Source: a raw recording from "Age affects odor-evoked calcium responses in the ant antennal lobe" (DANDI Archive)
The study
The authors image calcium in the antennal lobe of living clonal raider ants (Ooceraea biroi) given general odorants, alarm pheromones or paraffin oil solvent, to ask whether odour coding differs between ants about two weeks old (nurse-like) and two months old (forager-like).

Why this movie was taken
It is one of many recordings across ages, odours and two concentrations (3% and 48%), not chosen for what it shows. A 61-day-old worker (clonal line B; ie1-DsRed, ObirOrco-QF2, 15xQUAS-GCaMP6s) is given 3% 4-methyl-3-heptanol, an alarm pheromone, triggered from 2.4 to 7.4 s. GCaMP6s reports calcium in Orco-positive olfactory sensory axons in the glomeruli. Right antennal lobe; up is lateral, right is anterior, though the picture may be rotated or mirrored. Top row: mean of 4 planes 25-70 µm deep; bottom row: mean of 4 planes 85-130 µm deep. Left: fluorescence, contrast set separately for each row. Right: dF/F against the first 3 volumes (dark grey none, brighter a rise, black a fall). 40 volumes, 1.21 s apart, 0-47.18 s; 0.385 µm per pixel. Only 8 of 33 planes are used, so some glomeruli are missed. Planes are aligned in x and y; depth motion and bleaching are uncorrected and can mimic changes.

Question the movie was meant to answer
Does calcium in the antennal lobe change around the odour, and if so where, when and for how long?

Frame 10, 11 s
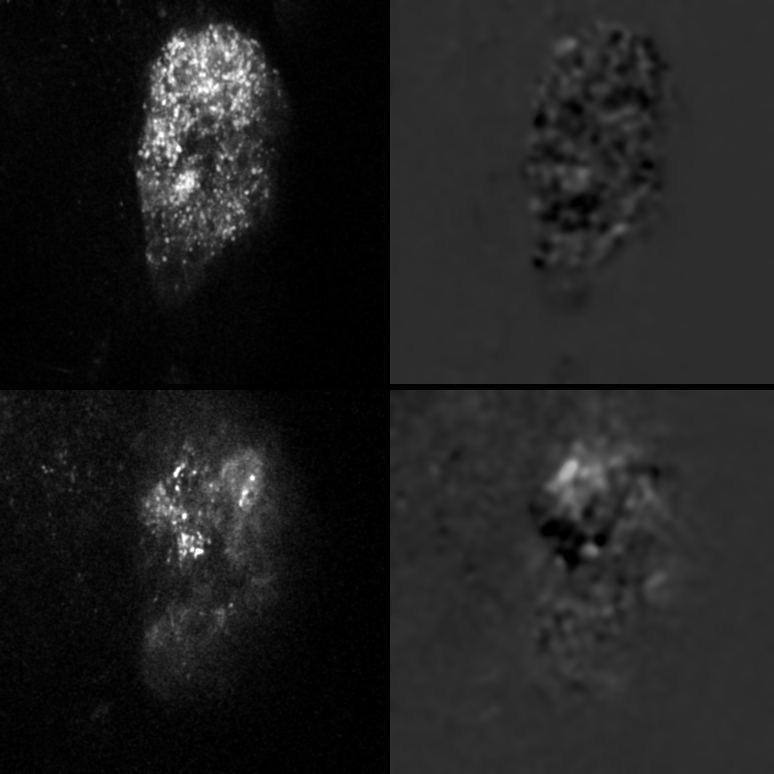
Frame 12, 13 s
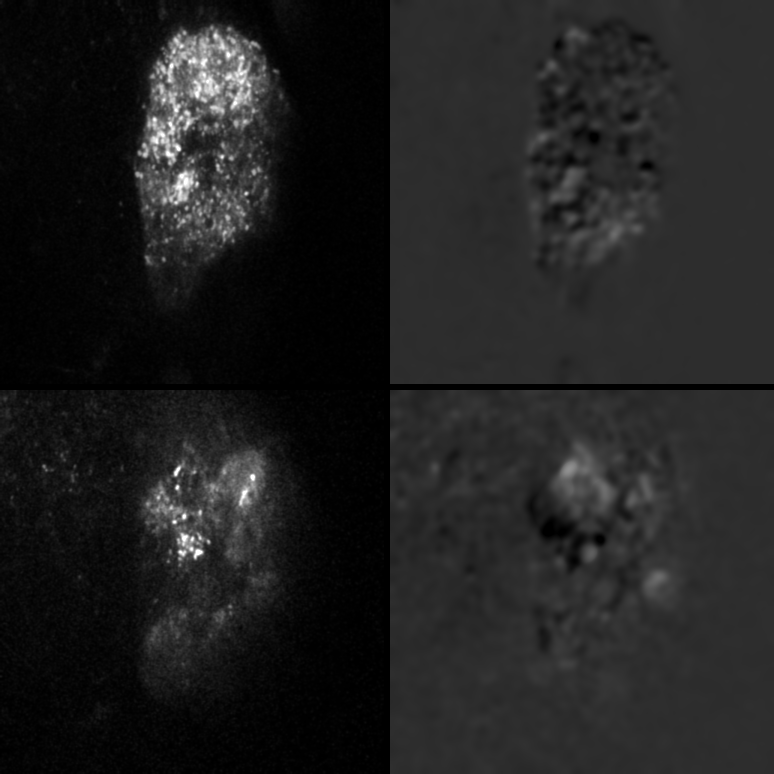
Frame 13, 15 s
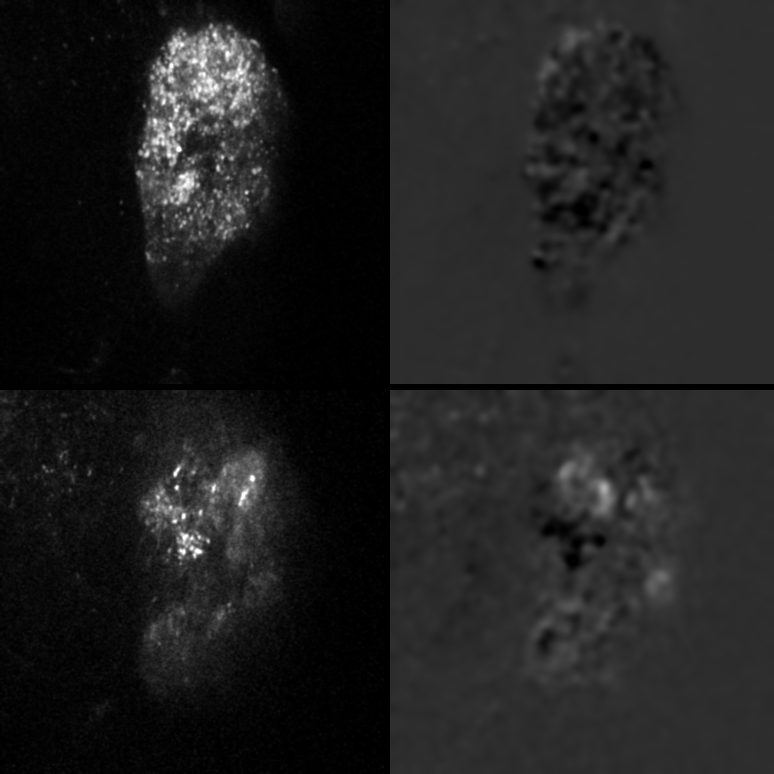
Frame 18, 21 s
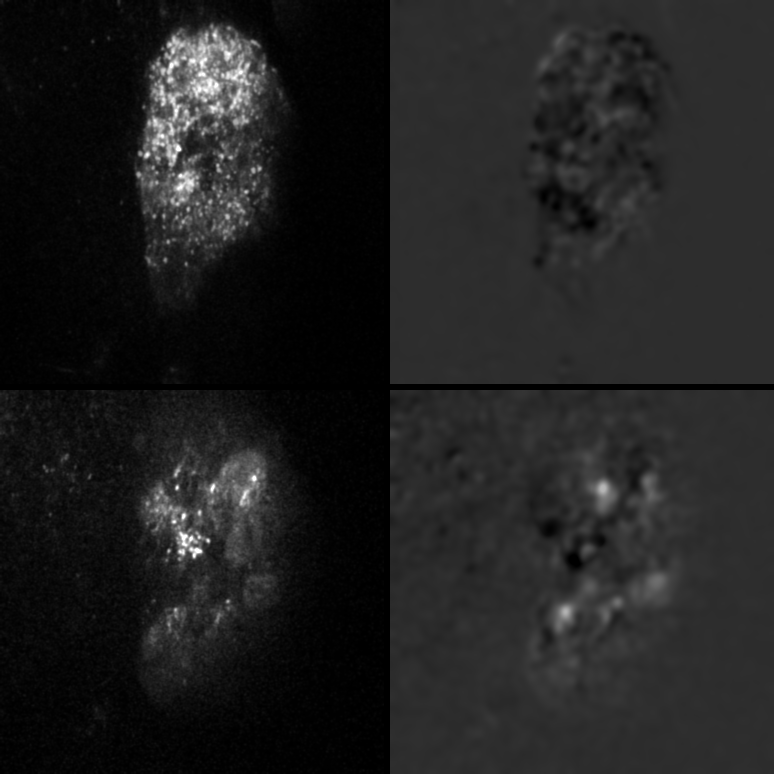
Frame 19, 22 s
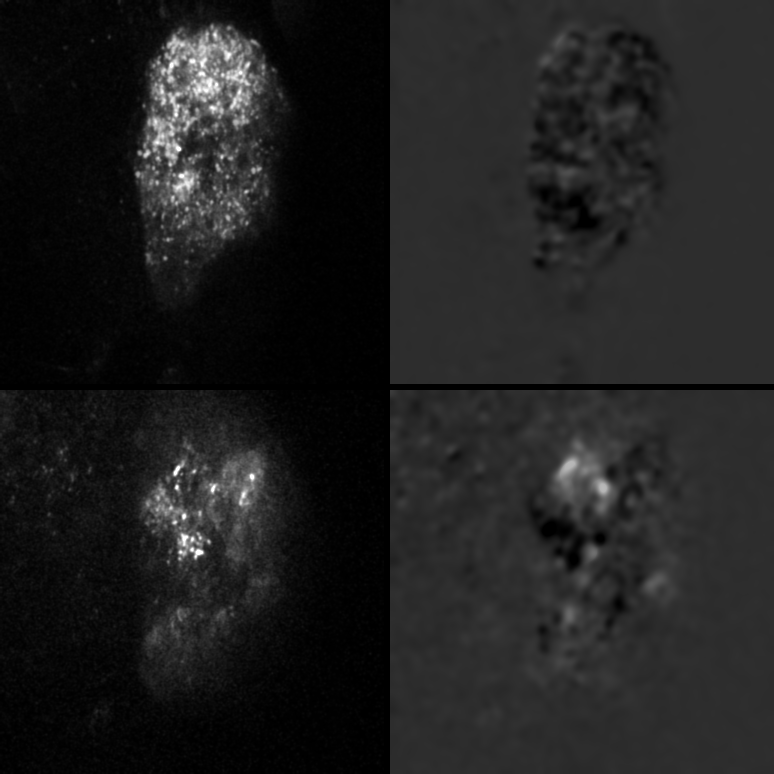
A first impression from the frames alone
One deep glomerulus responds late, builds slowly and stays raised for more than 30 s after a 5 s alarm-pheromone pulse. Seen: this patch is near baseline through most of the pulse and rises at 8 s, about 1 s after the valve closed. It holds near 30%, steps to about 60% at 13 s, peaks near 70% at 19-21 s, and is still about 27% up at 47 s. It stays in place through many tissue shifts, including 35 and 39 s, when deep anatomy lies near its starting arrangement. Earlier notes report a rise from 8 s in another pheromone trial on this ant, and no sustained rise to 3% ethanol. Established: GCaMP6s decays over roughly a second or a few, so indicator kinetics alone should not give tens of seconds. Inference: pheromone lingering at the antenna, prolonged firing of the sensory neurons, or slow presynaptic calcium removal. A persistent alarm signal could keep the ant alert after the odour source stops.

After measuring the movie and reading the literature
Slow, long-lasting glomerulus response to an alarm pheromone
In one old clonal raider ant, a small deep spot in the smell centre brightened shortly after a 5-second puff of alarm pheromone in both trials and stayed bright for roughly 20 seconds or more, but a delayed and lingering odour could explain this as well as anything special in the neurons.

Two things could not be tested and limit everything below: no odour was measured at the antenna, and these are averages of four planes without depth registration, so a small depth shift can look like a change in calcium.

The ant received five seconds of 3% 4-methyl-3-heptanol, an alarm pheromone. One compact deep patch at the anterior-medial edge of its antennal lobe is near baseline at 7.3 s, about 0.3 above it from 8.5 s, about 0.75 at 19-21 s and 0.29 at 47 s. In a search that did not use the patch's position, and after subtracting movement shared with surrounding tissue, it had the largest early step in 2 of 2 pheromone trials of this ant; no point reached that size in its ethanol trial. A similarly placed patch steps in 1 of 2 other ants given the pheromone, though the motion control is weak there; in the second, tissue motion prevents a match. An evoked calcium rise is therefore well supported in one ant and probable in a second.

Several measurements cut the first reading down. The slow climb to 20 s occurs in 1 of 3 movies, as does clear elevation beyond 30 s. Before correction, a motion-prone spot steps as much as the patch (0.39 against 0.40). The patch drops to baseline when the brain shifts at 40 and 44 s. In the ethanol trial the same site drifts upward late, and a neighbouring spot rises 0.23 early. The secure odour-linked elevation is thus roughly 20 s, with a smaller, uncertain excess later.

Nor does a rise after valve closure mark an off-response. The authors treat volumes 1-5 as preceding responses, take peaks over volumes 9-14 and integrate to volume 40. A 48% ethanol spot in another ant begins about 3.6 s after the trigger and takes until about 31 s to fall by half. Long tails are common among responding spots, although the first trial keeps more of its step than the 48% ethanol spots do.

The best explanation, inferred and not shown, is a real sparse pheromone response whose timing mostly reflects slow arrival and clearance of odour. Continued firing or slow calcium removal may contribute. Keeping the ant alert is speculation.

The source paper already analyses this class of response, and its Figure 3 caption describes time series at 48%; I could not see the figure. The passages I read remark on slow decline only for 3-hexanone in PGb. Prolonged calcium in sensory axons is described in Drosophila. What remains new is small: single-trial persistence at 3%, cause unknown. An odour trace, full three-dimensional registration and solvent trials would decide it.

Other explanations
1. Prolonged firing or slow presynaptic calcium removal outlasting the odour. For: decay far longer than GCaMP6s (established knowledge); 0.99 kept in the first trial. Against: only 0.58 in the second, and long tails elsewhere. Untested; about 25% as main cause. 
2. Depth motion or drift producing the rise. For: motion-sensitive site (ring slope 1.4-2.4), nearly equal uncorrected motion spot, R2 0.68-0.89 from motion components alone, ethanol excursion to 0.59. Against: ring at 0.09 or less at frames 8-12 in the same ant's two trials and 0.11 or less in the other ant; largest corrected step in 2 of 2 trials; step term 0.27 +/- 0.05 and 0.37 +/- 0.08 (weak in the other ant, 0.15 +/- 0.07). About 7% for the rise, about 50% for a substantial part of the signal after about 30 s. Averaging four planes could itself turn a small depth shift into such a change. 
3. A true off-response or long-latency response. Against: the authors' windows and seconds-long lag with ethanol. About 4%. 
4. Air-flow or solvent response. Against: patch has no clear step with 3% ethanol through the same valves and solvent; authors checked paraffin oil at the start. But a neighbouring spot rises 0.23 with ethanol, and no solvent movie was available. About 4%.

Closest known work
Nearest: PMC11265976 (opened): same dataset, odour and age, same kind of sparse glomerular response, integrated over frames 6-40; differs in plotting 48% and not discussing persistence for this odour. What is left as new is small: single-trial persistence at 3% in one glomerulus, cause unknown. 
PMC5960692 (opened, passages): Drosophila sensory-neuron axons and higher layers show 'prolonged' and 'off' calcium responses that outlast a 10 s odour and depend on the odorant; differs in species, indicator and a timescale of seconds. 
PMC3499765 (opened, passages): fly sensory-neuron dynamics depend on receptor type, odour pulses checked by photoionisation detector; names odour clearing as a difficulty; differs in millisecond-to-2 s pulses and spikes. 
PMC4994068, PMC11449909 and PMC13066794 (abstract openings only): sustained OSN responses sharpened presynaptically; coding of stimulus duration and offset; long post-odour activity in locust and mouse. 
The authors' earlier 90-day-old ant paper (their ref. 18), the likeliest place for such time courses, was not found by search, and the id I tried from memory was not in the open collection.

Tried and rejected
Motion as the whole cause: judged unlikely from ring correction, motion-component regression, local contrast and a blind search. The slow two-step build as a property of the glomerulus: rejected, 1 of 3 movies. Elevation beyond 30 s as a repeatable feature: not supported, 1 of 3. A response starting because the odour stopped: rejected from the authors' windows and the ethanol onset. A strict automatic threshold (three frames above max of 3 SD and 0.15) was too noisy: frame 12 in the main movie, none in the second trial, frame 8 in the other ant; onset therefore rests on the visible step. Matching in rec_16034263 was abandoned, swings up to 2.2. My earlier statement that nothing else in the deep lobe steps as much holds only after ring correction. Checks failed on script errors.

